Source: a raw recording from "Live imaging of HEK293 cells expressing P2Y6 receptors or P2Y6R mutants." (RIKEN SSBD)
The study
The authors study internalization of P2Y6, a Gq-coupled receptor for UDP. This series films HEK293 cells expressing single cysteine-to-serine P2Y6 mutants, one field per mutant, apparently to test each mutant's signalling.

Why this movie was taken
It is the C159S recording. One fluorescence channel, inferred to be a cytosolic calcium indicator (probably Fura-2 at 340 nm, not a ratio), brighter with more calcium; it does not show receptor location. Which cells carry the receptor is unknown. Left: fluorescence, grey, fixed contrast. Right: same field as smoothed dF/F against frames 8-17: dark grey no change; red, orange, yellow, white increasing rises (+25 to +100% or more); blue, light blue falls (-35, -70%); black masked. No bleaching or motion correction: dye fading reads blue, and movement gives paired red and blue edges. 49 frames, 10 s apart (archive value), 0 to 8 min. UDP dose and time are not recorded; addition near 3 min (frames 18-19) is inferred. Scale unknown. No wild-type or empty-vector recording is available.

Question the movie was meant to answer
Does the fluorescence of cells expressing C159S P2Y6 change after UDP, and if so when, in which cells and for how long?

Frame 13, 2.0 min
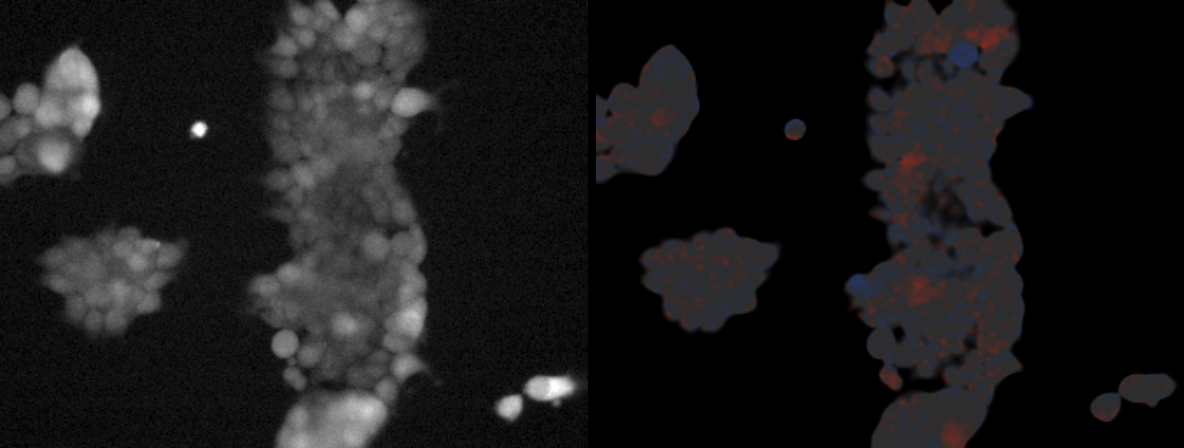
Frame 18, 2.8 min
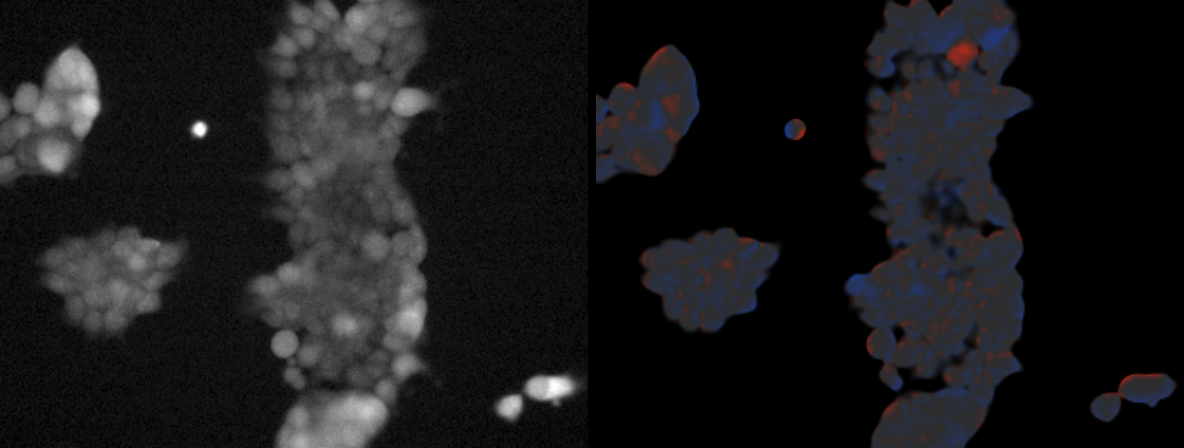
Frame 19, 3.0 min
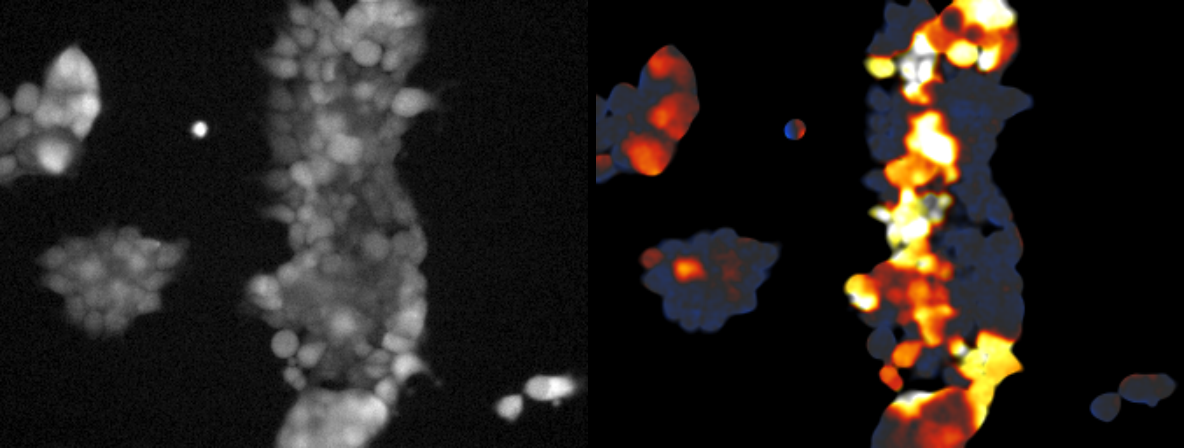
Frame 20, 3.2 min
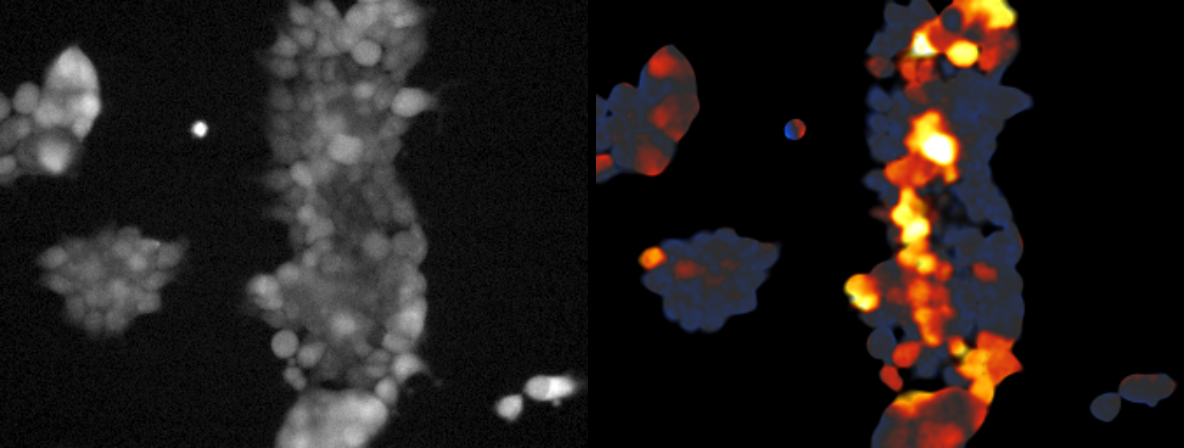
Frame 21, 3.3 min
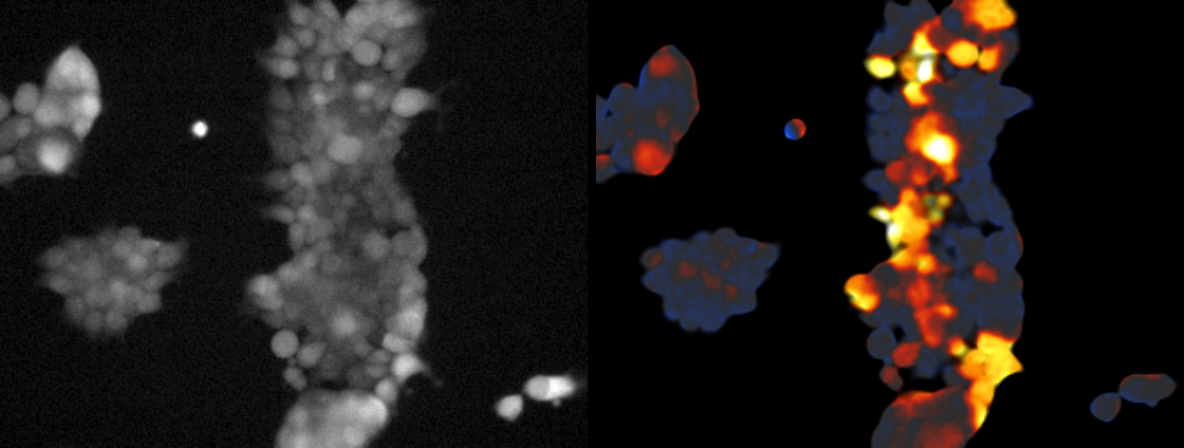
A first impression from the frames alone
Cells active before the inferred addition all belong to the later responding set. Seen: single cells spike at 2.5 and 2.7 min, and weaker flickers appear at 1.3-2.2 min. By my earlier count, about ten such spots all lie in areas that rise at 3.0 min, although responders cover only about 40% of the cell area. Inference: resting activity may need the same receptor, through leaked nucleotides or unprompted receptor activity, or both may mark generally excitable, well-loaded cells.

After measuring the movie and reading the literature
Cells flickering beforehand are mostly later UDP responders
In five films of cells given mutant UDP receptors, 17 of 19 separate calcium flickers seen before the inferred UDP addition were in cells that later responded to it; the added receptor being slightly active at rest would explain this but was not tested.

The tests that would settle the cause cannot be run here: there is no receptor label, empty-vector field, antagonist or apyrase. What can be tested is the overlap, and it holds with exceptions.

P2Y6 is a Gq-coupled receptor, so a cell that carries it can turn UDP into a calcium rise. In the C159S movie some cells also show calcium transients before the inferred addition. Two are unmistakable in the raw traces: +75% in frame 17 near the sheet's top and +40% in frame 16 at the bulge tip, both followed by the large rise in frame 19. Weaker flickers start by frame 3. Above 6%, 7 of 61 responder segments and 0 of 78 non-responders flicker.

All four other mutants show the same direction on one to three events each. Over five movies, after merging adjacent segments, 17 of 19 flickers above 5% and 13 of 13 above 6% are in responders, against 7.7 and 5.4 expected (P=0.00005). So 'all' becomes 'nearly all', and the reverse is not true: only 13 of 202 responders flicker above 6%.

Could the processing have made this? The movies are 8-bit exports of one channel, not projections; I used the grey panel, not the smoothed colour map. Sign-flipped events also favour responders (9 of 10 below -4%), which weakens the faintest flickers. But the pattern survives dropping those segments, other response definitions, no motion correction (18 of 20 above 6%), and scaling by each cell's noise, where no sign-flipped event remains (8 of 9). Injected transients are found as well or better in non-responders. Signal mixing between overlapping cells remains possible at borders.

Why might the sets match? I infer that receptor expression is patchy and lends its host some resting drive, unprompted or from released nucleotide. The nearest paper, PMC11817550, reports spontaneous oscillation in P2Y6-transfected HeLa cells, absent with empty vector or a G-protein-uncoupled mutant and persisting under MRS2578. It was seen on silicon, not glass; the substrate here is unknown. Also against a simple receptor account, flicker share does not rise steadily with response size. General excitability stays a serious rival. Early UDP leak is unlikely, since the largest C77S and C220S events are at frames 5 and 11.

Left as new is the within-field comparison with silent neighbours, in HEK293 cells expressing these five mutants. The source paper was not readable. A longer baseline in tagged-receptor and vector cells, with and without antagonist or apyrase, would decide.

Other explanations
1. Generally excitable cells or fuller stores, independent of P2Y6 level (about 25%). For: would mark the same cells in both phases; no dose relation with response size. Against: brightness and edge position are matched in the test, but store content is not measured. Not excluded.
2. Cell-to-cell variation in native nucleotide receptors (about 8%). For: vector-matched HeLa work shows native ATP responses. Against: many cells stay silent to UDP. Not excluded.
3. Noise, motion, baseline or detection bias (about 3% for the whole pattern; higher for single 4-6% events). For: sign-flipped events also favour responders; responders are slightly noisier. Against: z-scaled test has no sign-flipped events; injection recovery is equal or worse in responders; the result survives without motion correction and with other response definitions.
4. Early UDP leak (about 3%). For: the two largest C159S events come 10-30 s before the rise. Against: flickers from frame 3; the largest events in C77S and C220S are at frames 5 and 11.
5. Chance (about 1%): pooled P=0.00005.

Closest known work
PMC11817550 (Cells 2025; opened, methods, results and part of the discussion read). Same: P2Y6-transfected cells, Fura-2 AM, AquaCosmos, spontaneous calcium activity before agonist in about 30% of receptor-positive cells. Stronger controls: empty vector, AAY mutant, MRS2578, calcium-free medium, RGE mutant. Differs: HeLa, mouse P2Y6, regular oscillation on silicon and none on glass; positive cells were chosen by 3-pUDP response, so non-responding neighbours were not compared. Left as new: the within-field comparison of responders and non-responders, in HEK293 expressing cysteine mutants.
PMC4171090 (abstract only): damage-released UDP acting through P2Y6 in bronchial epithelium.
PMC7506554 (abstract only): overexpressed GPR101 constitutively active through Gs and Gq/11.

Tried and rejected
Larger watershed segments diluted flickers and the script stopped before C52S finished; replaced by 4-px-radius cores. The blob detector also picked a motion doublet in C52S, edge noise in C119S and a probable correction halo in C159S (yx 45,207), so it was not used for statistics. Its C220S event outside responders (yx 194,249, +8.7%) did not pass 5% as a cell core; it is a possible further exception. Counting adjacent same-time segments twice: corrected, 21 became 19. Excess baseline noise in responders: P=0.009 in C159S and 0.03 in C52S, not significant in three, so not claimed. A mutant-specific rate: one field per mutant, so not interpretable.

